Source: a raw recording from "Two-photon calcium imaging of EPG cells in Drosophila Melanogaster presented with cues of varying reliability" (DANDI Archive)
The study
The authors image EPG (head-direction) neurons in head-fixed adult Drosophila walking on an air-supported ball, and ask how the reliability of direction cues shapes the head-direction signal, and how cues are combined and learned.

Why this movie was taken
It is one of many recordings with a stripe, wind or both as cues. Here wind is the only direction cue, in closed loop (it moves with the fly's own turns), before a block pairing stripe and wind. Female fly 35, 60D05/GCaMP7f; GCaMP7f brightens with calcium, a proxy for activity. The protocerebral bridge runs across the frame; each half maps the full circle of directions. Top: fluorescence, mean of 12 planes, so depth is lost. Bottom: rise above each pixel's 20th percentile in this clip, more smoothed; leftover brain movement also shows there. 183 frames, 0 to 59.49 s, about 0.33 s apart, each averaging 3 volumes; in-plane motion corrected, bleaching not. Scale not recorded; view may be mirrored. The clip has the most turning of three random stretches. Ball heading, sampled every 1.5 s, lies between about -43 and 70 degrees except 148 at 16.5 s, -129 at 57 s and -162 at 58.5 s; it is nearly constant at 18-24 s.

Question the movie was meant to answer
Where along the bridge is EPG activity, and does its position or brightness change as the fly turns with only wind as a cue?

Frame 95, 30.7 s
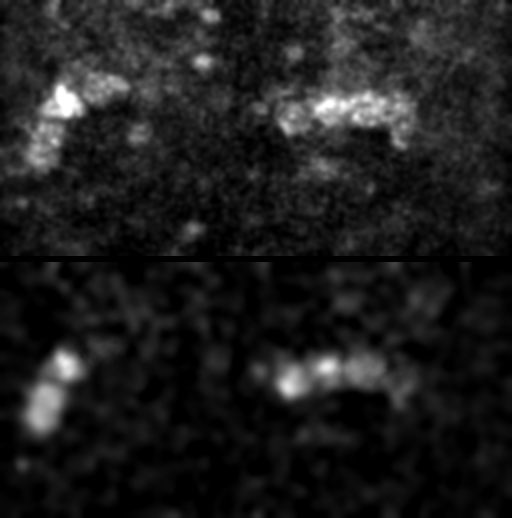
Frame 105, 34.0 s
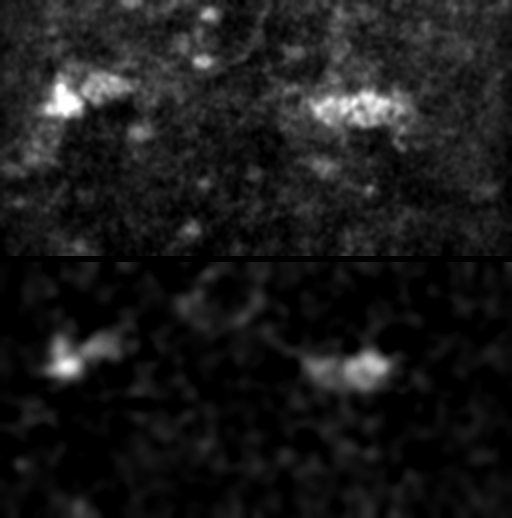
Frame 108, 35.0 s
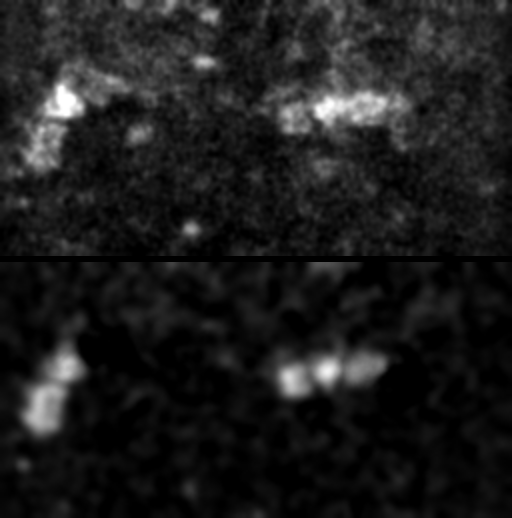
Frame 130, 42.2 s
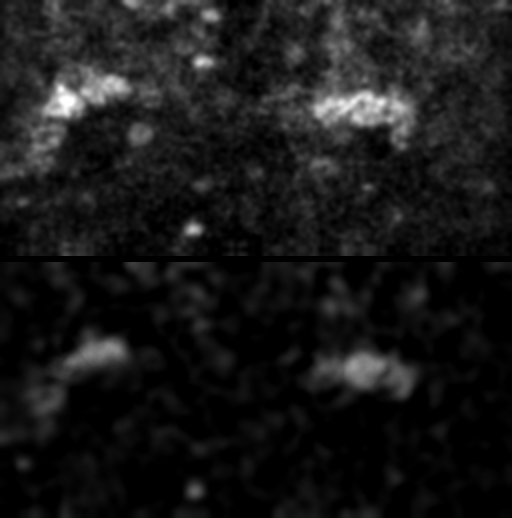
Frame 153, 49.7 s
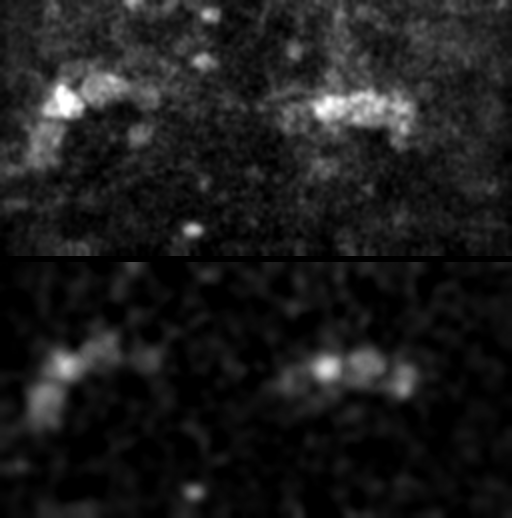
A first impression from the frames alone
Two EPG activity peaks coexist about three glomeruli apart, and one replaces the other without filling the gap. Seen: at 44.1 s the outer left and a medial right glomerulus are active together with the right copy's lateral glomerulus and a weak medial left partner, while glomeruli between lie near or below baseline. By 44.5-44.8 s the second pair dominates. Sampled heading moves only from 48 to 56 degrees. Established: recurrent excitation and broad inhibition should favour one bump that slides. Inference: when the bump is weak, inhibition may permit two competing groups, so the offset resets by a jump. A fast sweep blurred by averaging three volumes and by calcium decay is the main alternative, but the second right peak is present for over a second and the gap stays dark.

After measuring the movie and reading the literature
Fly compass briefly shows two weak activity peaks
In one fly, once, compass neurons showed weak activity at two separate headings for one to one and a half seconds; an activity peak sliding at moderate speed does not explain it well, but averaged images cannot tell two true peaks from one that jumps or flips very fast.

What could not be tested comes first: single volumes and full-rate heading were unavailable, so two simultaneous peaks cannot be separated from one peak flipping quickly. Averaging three volumes, averaging planes, calcium decay and choosing this clip for its turning could together produce such frames.

EPG compass neurons normally carry one peak, seen once in each bridge half. In one event, in one of five scored clips, both halves showed activity at two places for three frames (44.1-44.8 s). In interleaved compass order, the low points L2 and R3 fall between R2 and R4. Two reference states fit these frames much better than one. In-plane motion is negligible. The preceding three frames also favour two states, but the second spot is then nearly confined to the right half.

How dark is the gap? It depends on scaling. In dF/F, frames 137 and 138 have the clip's largest dips; with range scaling and smoothing the dips are ordinary. The display's percentile baseline exaggerates the darkness. The second peak does not take over: activity returns to the middle, and the offset from heading is the same before and after. The proposed offset reset is therefore not supported.

Bridge ends are neighbours on the ring, so I tested one bump across that seam. The intervening sector lights in this fly's stripe clip and is silent here, which argues against it.

I then fitted one moving bump with indicator decay to the event and to 13 other windows. At up to 300 degrees per second the event fits poorly (1 of 13 windows as bad) and the trough is missed. Lifting the speed limit helps the event by .47, and no other window by more than .12. At 600 degrees per second the error is ordinary (5 of 13 as bad), though the trough remains too shallow. The event window was picked afterwards and its frames were left out of the templates, which favours the other windows. A longer decay (0.7 s) also softens the result. Sampled heading does not predict the second place, but 11 of 40 samples miss as badly.

I favour a brief non-sliding state: simultaneous groups (40%) or jumping and alternation (30%), over a fast sweep (20%). Weak inhibition is untested. No clean repeat was found in four other scored clips; fly 32's candidate is one broad bump, so nothing is claimed about wind.

Bump jumps are known in flies (PMC5306390), and mouse resets lack secondary bumps (PMC10060160). The source fits one peak and drops poor fits from group analyses. What would be new is coexistence itself, seen once.

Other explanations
1. Fast continuous sweep out and back, blurred; about 20%. For: 600 deg/s fit ordinary; this fly makes big unsampled turns (-7, 148, 6 degrees at 15-18 s); weights sum to one bump. Against: needs about 600 deg/s with repeated reversals, trough too shallow; 300 deg/s fits poorly.
2. One weak broad bump with a notch from scaling and uneven brightness; about 8%. For: range-scaled smoothed dip is ordinary; 20th-percentile baseline high in gap. Against: dF/F dip is the clip's largest, both halves agree, one-template fit poor.
3. Movement or focus; about 2%. In-plane shifts <=.2 px and flat background; axial movement untestable in the plane mean.
4. One bump across the wrap-around; <1%. The sector between is labelled in the same fly's stripe clip but silent here.

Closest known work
Nearest: PMC5306390 (opened by search terms): reports, citing Seelig and Jayaraman 2015, that the fly bump jumps between two identical stripes, and that model bumps slide or jump, also spontaneously in darkness. Same: non-sliding change. Left as new, if real: two groups present together for about 1 s without two stripes.
PMC10060160 (opened by terms; mouse): fast resets at low gain, rotating through intermediate angles 'without the appearance of secondary bumps'. Same: low activity. Different: mouse, cue rotation, secondary bumps absent.
PMC12321575 (source, opened): same cells and wind cue; one-bump fits.
PMC5440168 (opened): normal one peak per bridge half.
PMC13450861 (opened): no term matched.
PMC9584540 (abstract only): multi-bump model rings.
PMC4704792 not available. Kim et al. 2017 (flow/jump after local stimulation) is a lead from memory, untested.

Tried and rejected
Changed from my first version: I wrote that one moving bump fits the event no worse than controls. Against 13 windows that fails at 300 deg/s and holds only near 600 deg/s. I also left out that in dF/F the dip is the clip's largest.
Rejected: wrap-around; in-plane motion; left-right mismatch, resolved by interleaving; fly 32 wind as a repeat; lasting offset reset.

